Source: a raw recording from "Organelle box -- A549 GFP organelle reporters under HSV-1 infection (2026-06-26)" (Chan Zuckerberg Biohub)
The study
Live A549 human lung adenocarcinoma cells, each well carrying one GFP-tagged organelle marker, are left uninfected or given mCherry-tagged herpes simplex virus 1 (HSV-1) at MOI 3 and imaged on a spinning-disk confocal.

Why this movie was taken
It is one of 32 fields from two virus-treated wells (B1, C1) with this marker; 9 fields from well A1 are uninfected controls. The collection records organelle reporters, cell form and virus signal together during infection. Fields of one well may overlap and are not independent replicates; nobody chose this one for what it shows. Four panels of one field: top left, GFP-tagged NPM1 (nucleolus marker), maximum projection that may not span the cells' whole depth; top right, label-free phase, one plane; bottom left, viral mCherry, which fills infected cells, one plane; bottom right, Hoechst (DNA), one plane. Seven frames, at 0, 3, 6, 9, 12, 15 and 18 h after virus was added; cells can move, divide or detach unseen between them. 0.352 µm per pixel. Fluorescence has gamma 0.7 and fixed contrast, and the brightest parts can saturate. No bleaching, drift or focus correction.

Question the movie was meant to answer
Over 18 h after virus is added, do the NPM1 signal, DNA stain, cell form and viral mCherry change, and if so when and in which cells?

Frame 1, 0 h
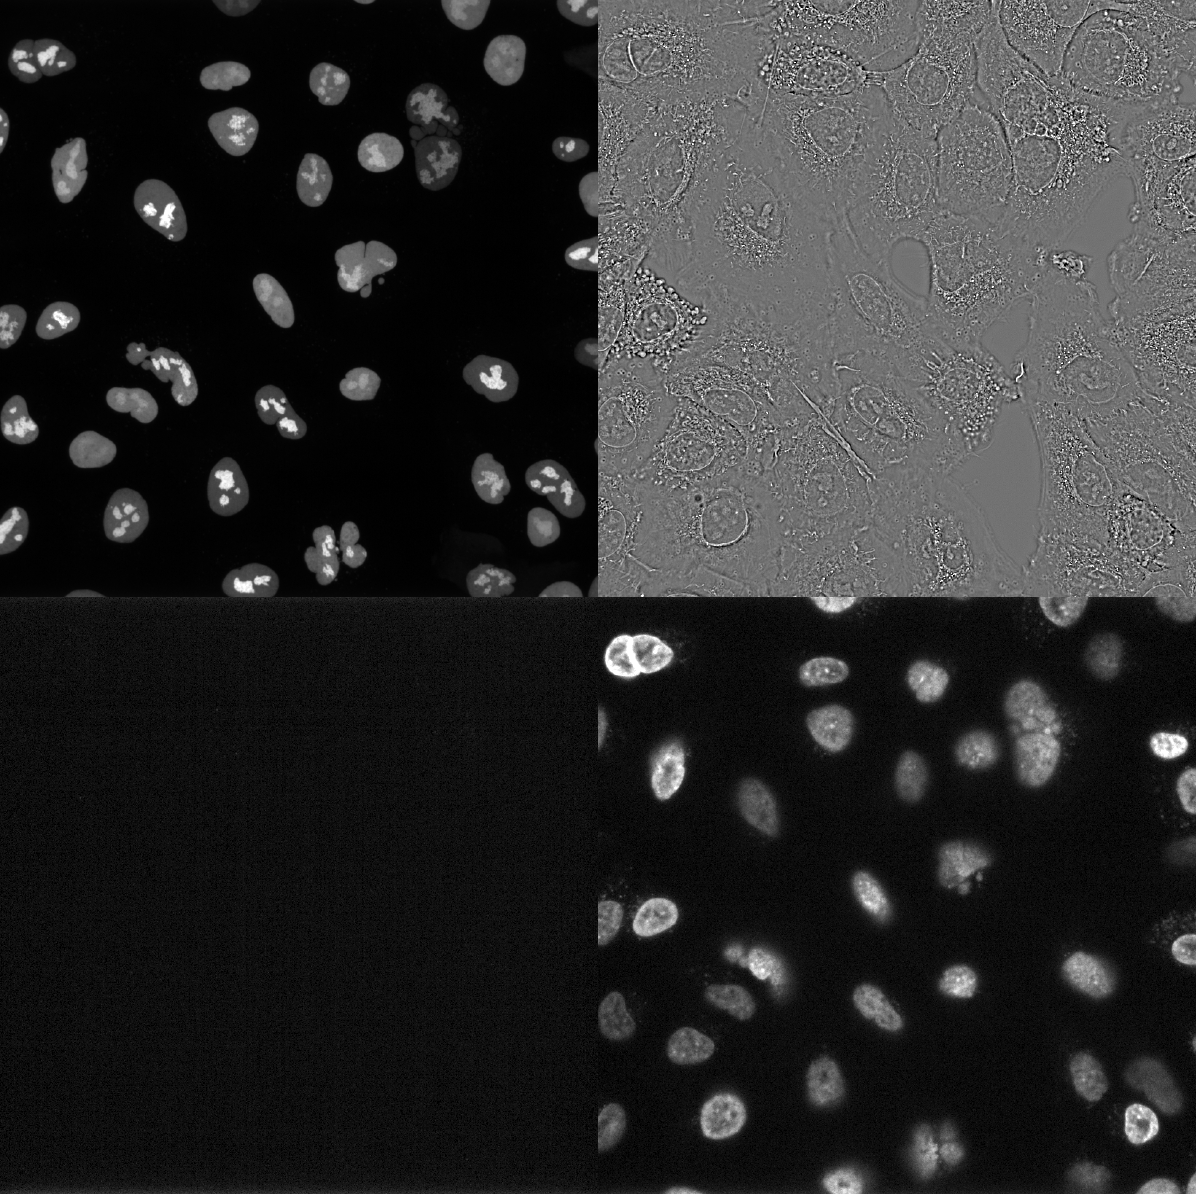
These A549 cells have just met HSV-1 and still look like an interphase epithelial sheet before viral gene expression. NPM1 is a nucleolar chaperone that helps assemble ribosomes; it concentrates in the granular outer layer of the nucleolus by phase separation and exchanges with a nucleoplasmic pool, so its distribution reports nucleolar organisation. HSV-1 replicates its DNA in this same nucleus. In other work, its replication compartments expand, push host chromatin to the margin and disturb nucleoli, and the experiment asks whether NPM1 follows.

At this point many nuclei hold several bright, irregular NPM1 bodies above a dimmer nucleoplasm, but others carry NPM1 almost evenly, with only faint nucleoli. That variation precedes any viral effect and probably reflects differences in reporter level or nucleolar state, so later dispersal must be judged cell by cell. Several nuclei are lobed or accompanied by small DNA-containing fragments, which suggests earlier division errors in this cancer line rather than infection. Hoechst shows no clear mitotic figures, and its unequal brightness may partly reflect nuclei lying outside the single plane. The cells are flat, spread and granular, with a few gaps between them. No mCherry rises above background, which cannot exclude virus that has entered but not yet expressed it.

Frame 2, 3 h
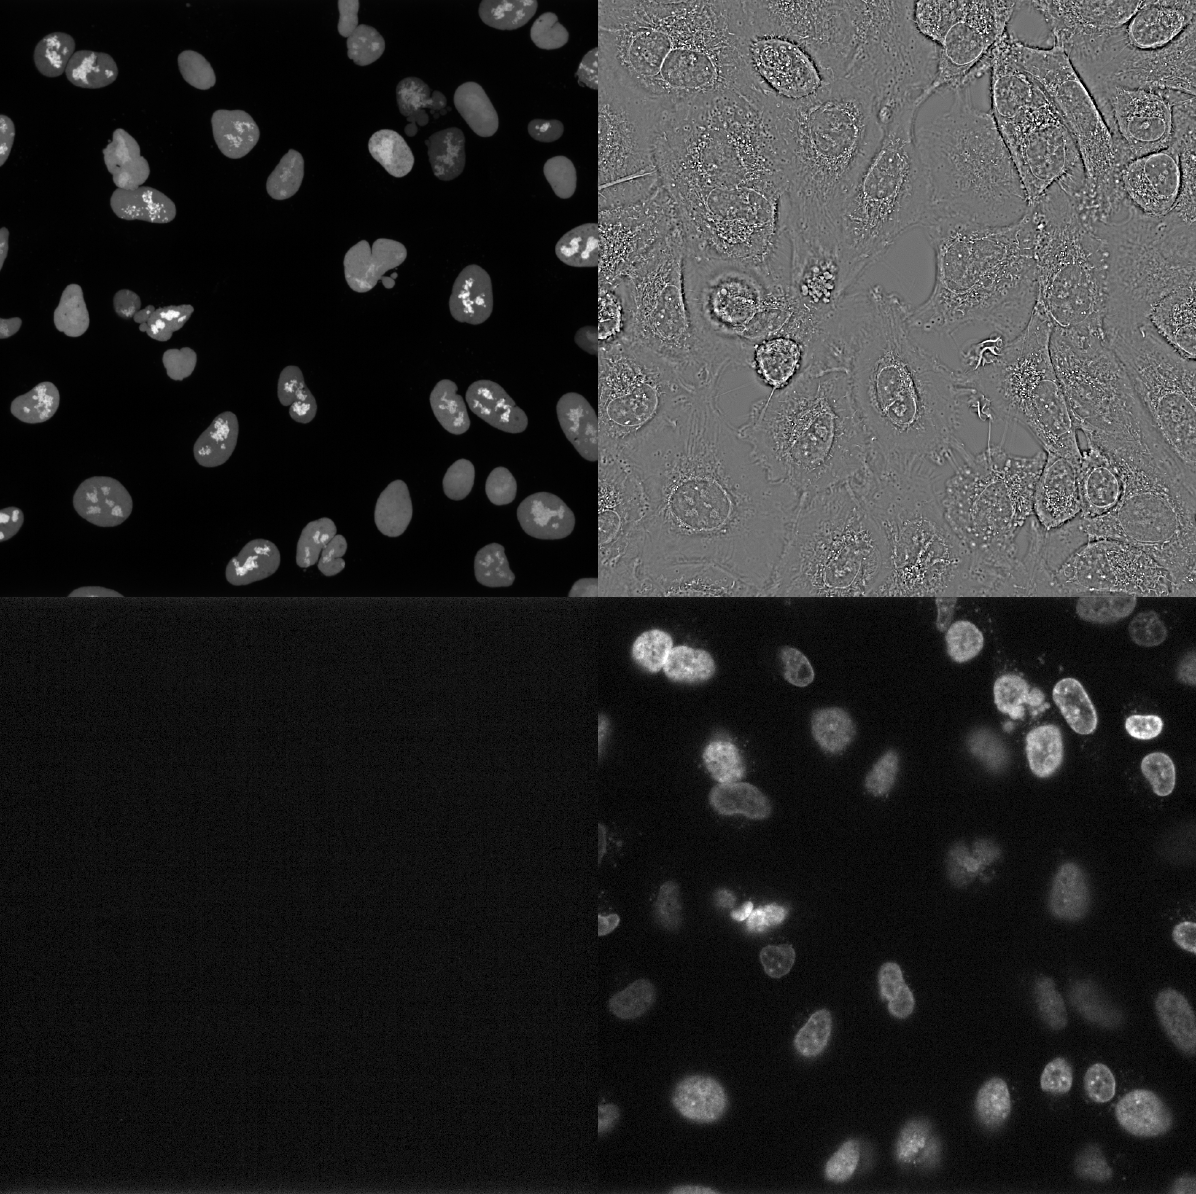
The cells are still remodelling as a motile, proliferating sheet, and no infected cell can yet be identified: mCherry stays at background in every cell. At 3 h, virus could already be in nuclei and expressing early genes before enough mCherry accumulates to see, so this silence does not show that cells escaped infection.

NPM1 still marks nucleoli in many nuclei, so there is no general nucleolar collapse. In some, including the touching upper-left pair, the bodies now look more finely divided than the compact masses at 0 h. This could be early nucleolar stress or ordinary nucleolar rearrangement, and cell movement makes matching uncertain. Smooth NPM1 nuclei were already present at the start.

Two small, similar, smooth-NPM1 nuclei now lie side by side at lower right, probably daughters of an unseen division. A few cells near the left-centre have rounded, one group beside bright, compact DNA; stress or death is possible, but nothing ties it to virus. Elsewhere Hoechst shows no consistent chromatin margination.

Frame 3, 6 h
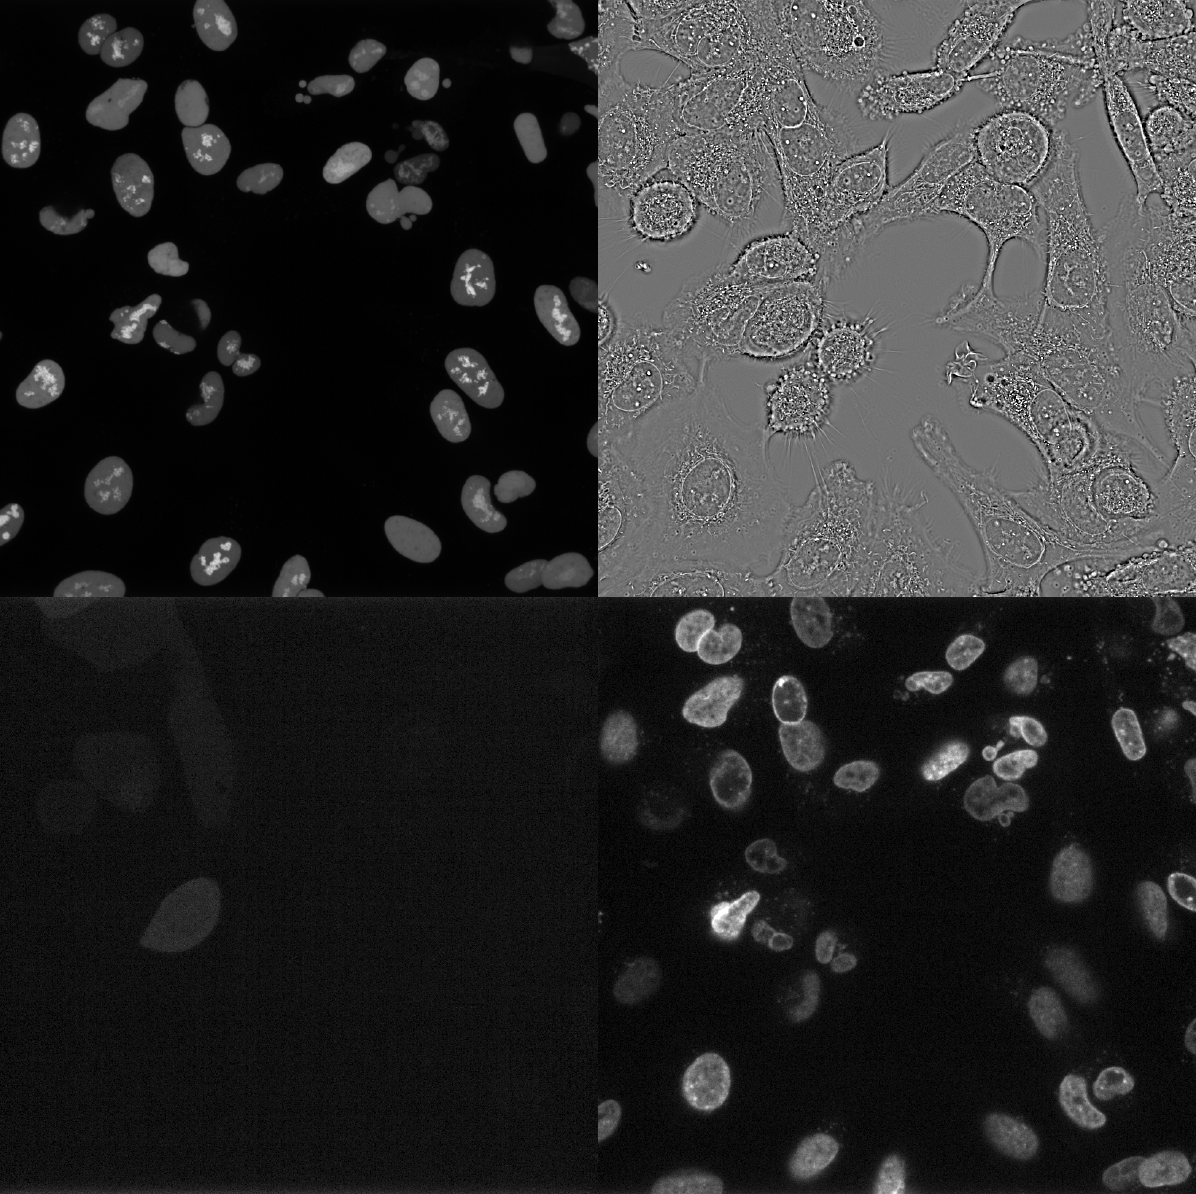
Viral gene expression is now detectable in a subset of cells: faint mCherry fills a cluster in the upper left, strongest in a lens-shaped cell left of centre, while most cells, about four in five measured nuclei, stay at background. Unequal onset at MOI 3 probably reflects differing viral dose, entry time or host state; in other HSV-1 work at MOI 5, reporter onset differed by more than 3 h between cells (PMC5671993).

Nuclear reorganisation appears in some of these cells. In the brightest, NPM1 lies in separated crescents around a dark gap where Hoechst is also weak; a rounded mCherry-positive neighbour has a crescent-shaped NPM1 nucleus. Nearby, Hoechst forms rims around dim interiors, with small NPM1 bodies in one nucleus. Expanding viral replication compartments could push chromatin and nucleoli aside, though nuclear indentation or death could also produce crescents. Rims also mark about a quarter of nuclei whose mCherry is still at background. Two uninfected control fields have almost none, so margination may begin before mCherry is detectable, though cell rounding could add to it.

Most cells without mCherry keep NPM1 in clear nucleoli or were of the smooth type already present. The sheet has opened, whereas control sheets are closing their gaps, and two spherical cells trailing retraction fibres lack mCherry, so retraction is not confined to visibly infected cells.

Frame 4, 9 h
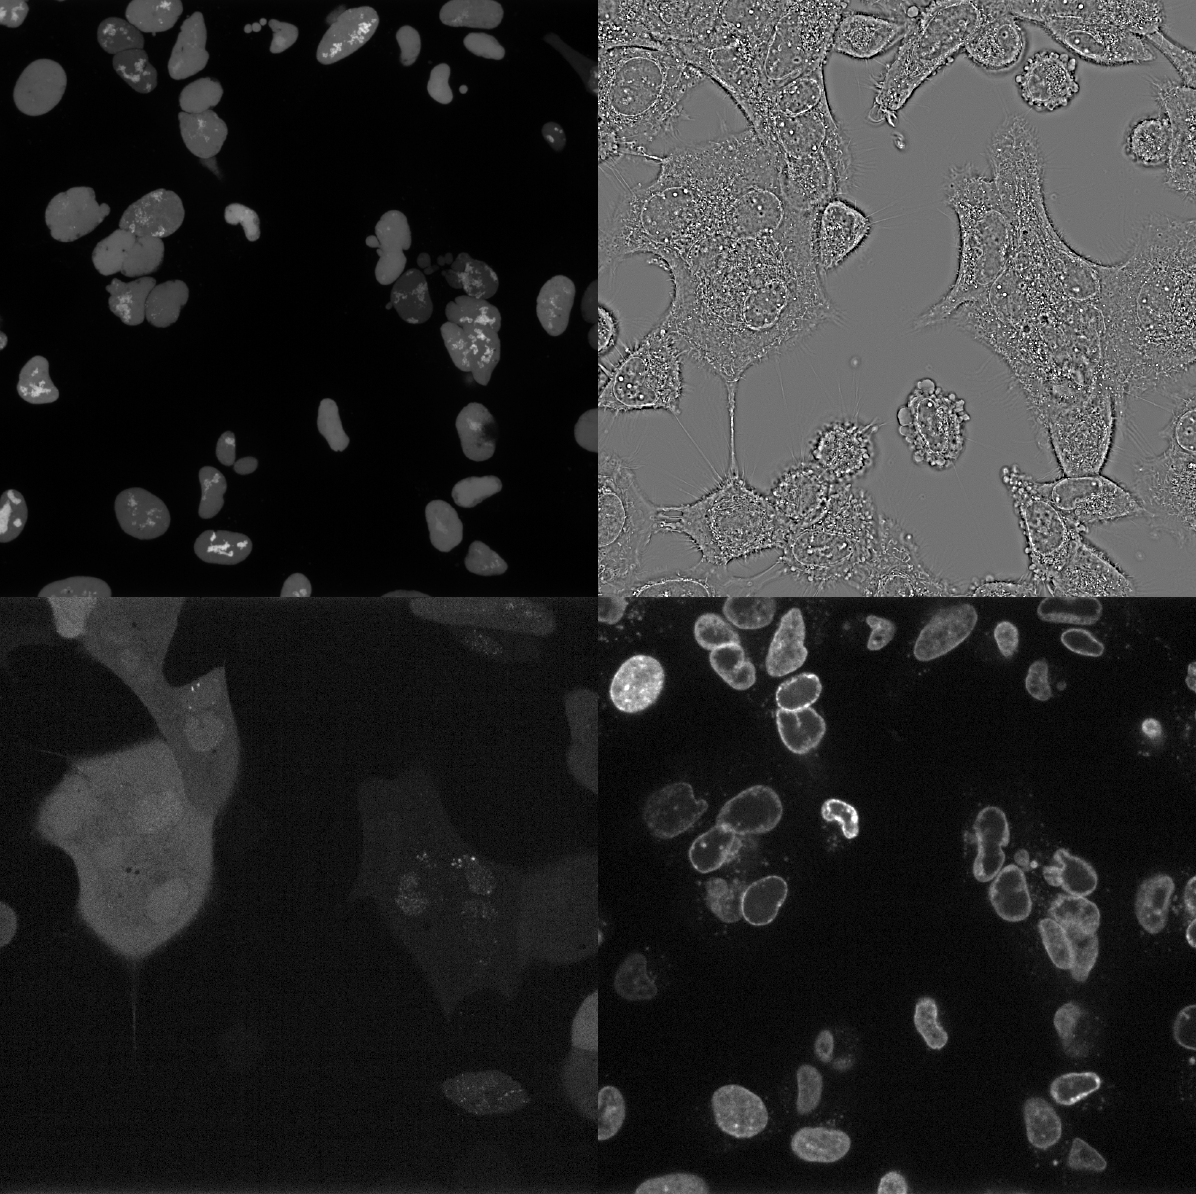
Infection has moved into strong viral expression, and neighbouring cells have probably fused. At left centre, one continuous mCherry-filled body holds about six clustered nuclei with no clear boundaries between them in phase. Cell fusion driven by viral surface glycoproteins would explain this, though the merger itself fell between frames and tight overlap is possible. A dimmer multinucleated group on the right, with granular mCherry over its nuclei, may be following, and an elongated cell at the upper margin also shows granular mCherry.

Nucleolar loss now goes with viral expression. Among nuclei that could be measured singly, clear NPM1 nucleoli remain in about 1 in 10 of the mCherry-positive ones but over half of the negative ones, such as those below the left group. The loss is uneven inside the fused groups, where some nuclei are nearly smooth and others keep scattered nucleolar fragments. Thin Hoechst rims around dim interiors mark most mCherry-positive nuclei and about a fifth of the negative ones, as expected if viral replication compartments fill them. HSV-1's UL24 protein can disperse NPM1 on its own (PMC3019417), so compartment growth need not be the cause of both changes.

Most rounded, blebbing cells still lack mCherry, but one below the centre shows a faint, whole-cell signal, so some blebbing cells are infected.

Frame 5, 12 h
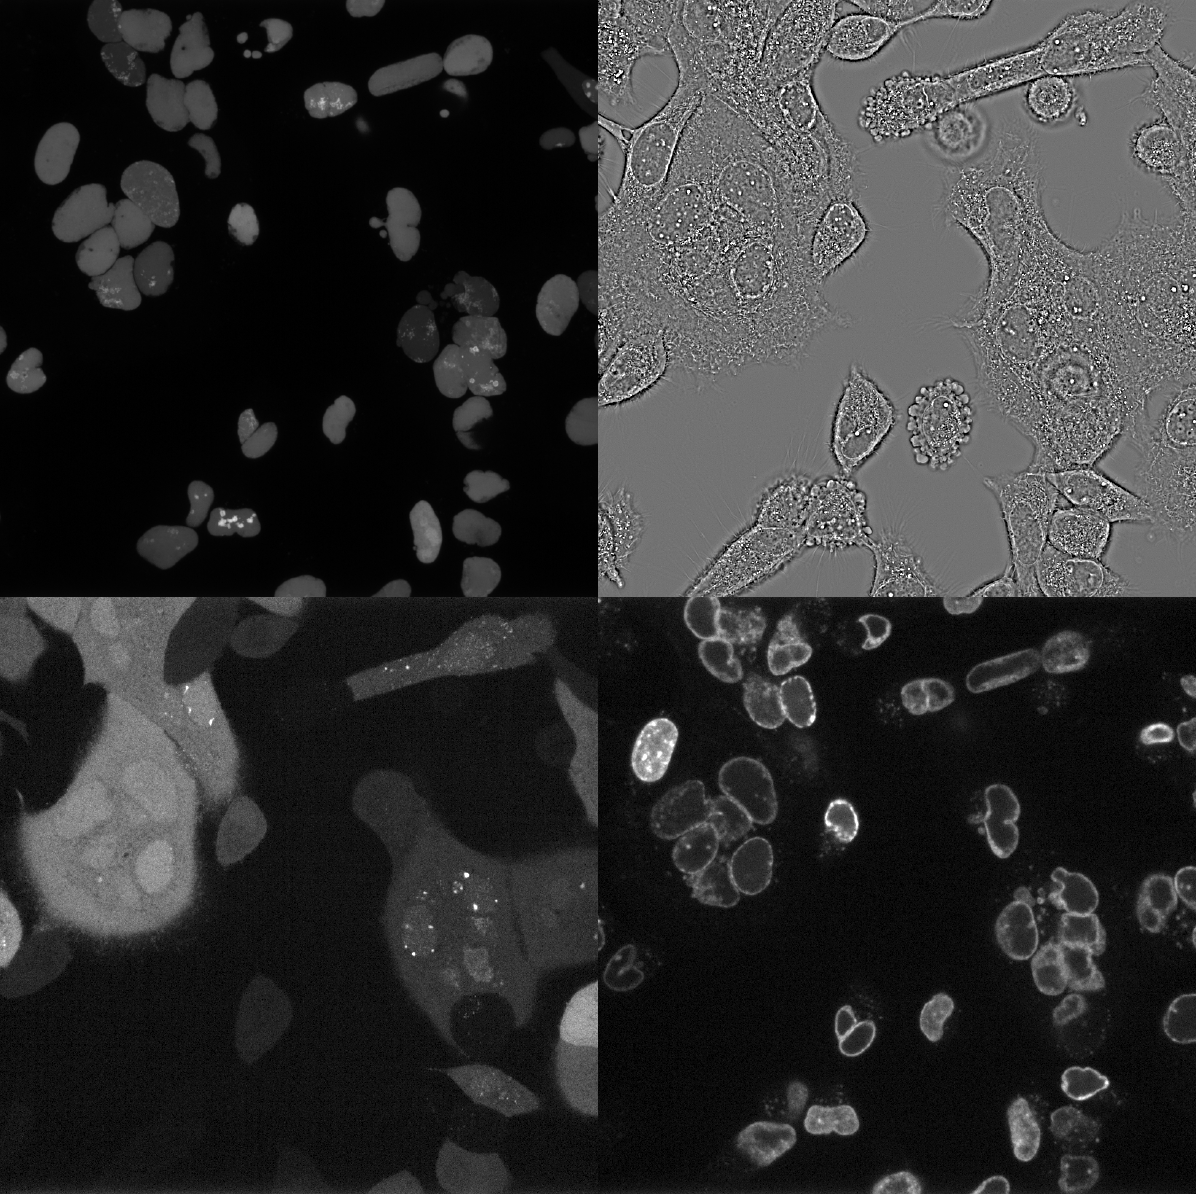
The infection has deepened and spread to more cells, now about three-quarters of measured nuclei, and NPM1 is losing its nucleolar pattern in most of the expressing ones. In the fused body at left centre, mCherry has roughly doubled and now stands out in several nuclei. Two of its six nuclei are large, at about 320 and 340 µm² against a typical 200 µm² in uninfected controls; the others are near that size. Hoechst forms thin rims in several of them, and NPM1 is nearly smooth in most, with small fragments in a few. Viral replication compartments probably fill these interiors while NPM1 moves from nucleoli into the nucleoplasm. A clear step in mCherry still separates this body from the dimmer cells above, so they have not yet merged.

The right-hand group has also lost most nucleolar NPM1, though fragments persist. Its nuclear mCherry grains have become fewer, brighter foci, perhaps viral assembly sites or reporter aggregates. The elongated upper cell, probably the granular one at the upper margin at 9 h, has brightened about twofold, while new, weaker expression in several isolated cells reflects late onset or secondary spread. One of these, below the centre, is probably the faintly positive blebbing cell, now spread into a spindle with two small rimmed nuclei.

One mCherry-negative nucleus near the bottom keeps compact nucleoli, but another at upper left has smooth NPM1 with textured, unmarginated chromatin, so smooth NPM1 alone does not identify infection. The remaining blebbing cells lack clear mCherry.

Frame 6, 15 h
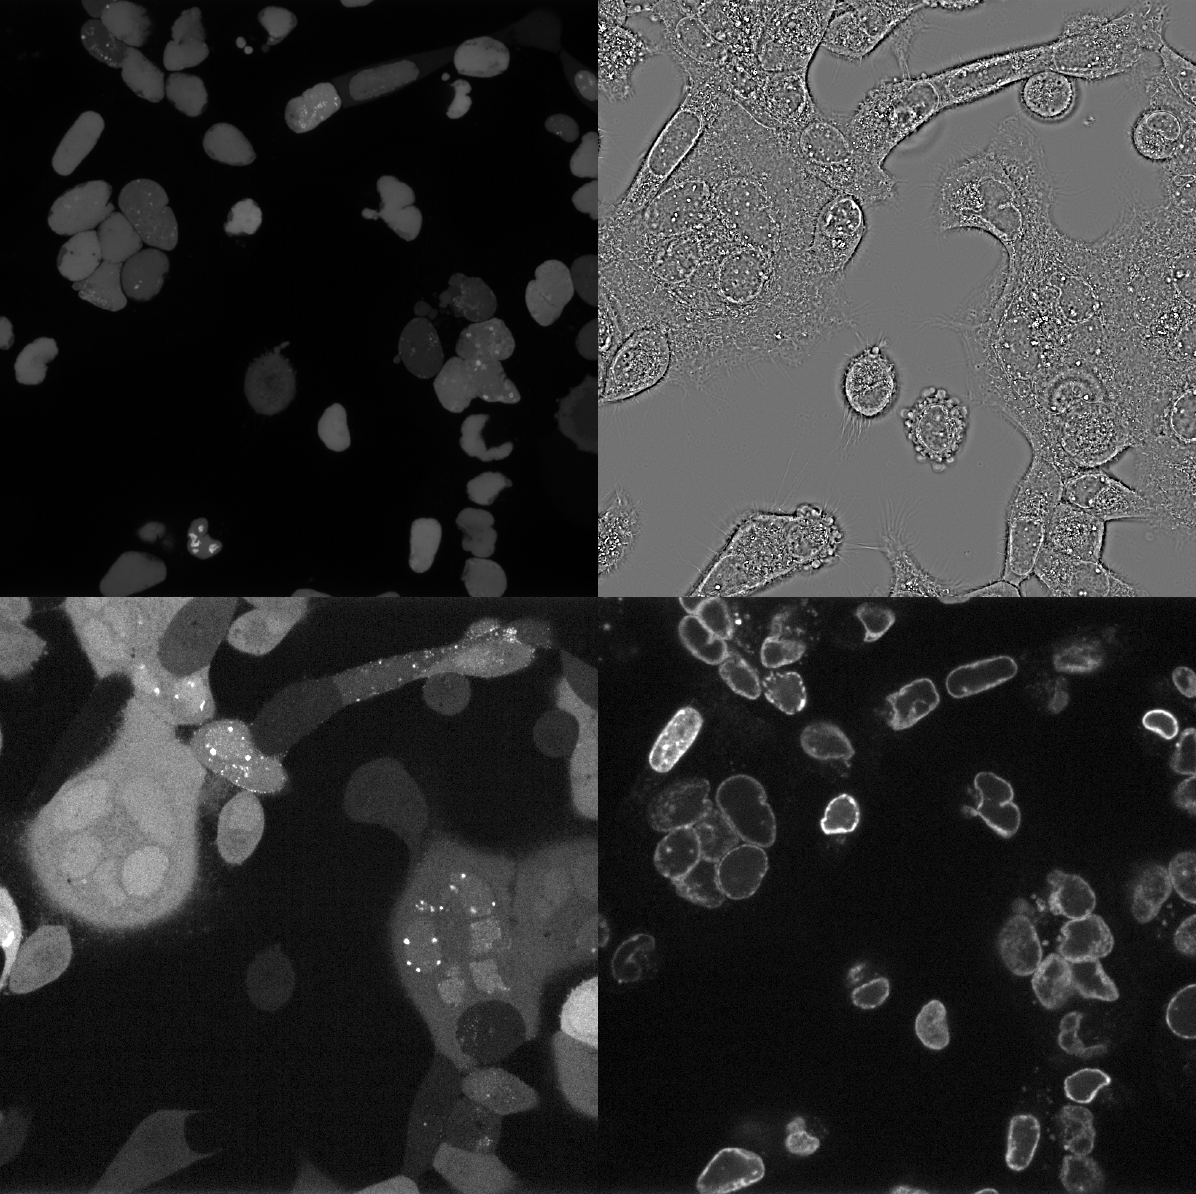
The left-hand fused body has probably absorbed the infected cells above it. The step in mCherry that separated them at 12 h is gone, and the signal runs evenly from one into the other, as expected once cytoplasm mixes. Infection is also still recruiting cells: about nine in ten measured nuclei now lie in mCherry-positive cells.

In some cells NPM1 now appears to be escaping the nucleus. The rounded cell below the centre held GFP in two nuclei at 12 h; GFP now fills its whole body, while Hoechst remains a small rimmed nucleus plus fragments. In a brightly mCherry-filled cell at the right edge, GFP also floods the cytoplasm and falls about fourfold in the nucleus, although the Hoechst rim stays continuous. With no condensed mitotic chromosomes, a leaking or ruptured nuclear envelope, or altered transport, is likelier than division. Weaker cytoplasmic GFP appears in the elongated upper cells.

At lower left, a nucleus that had textured chromatin and small NPM1 bodies is now smooth for NPM1, with a Hoechst rim and new, modest mCherry, so both changes can accompany early viral expression.

In the right-hand group, mCherry stands out in most nuclei, while NPM1 fragments fade. The blebbing end of the upper elongated pair has respread and gained mCherry, so its blebbing was reversible and preceded visible infection. A shrunken, lobed nucleus near the bottom without clear mCherry keeps compact nucleoli, so cell injury alone need not disperse NPM1.

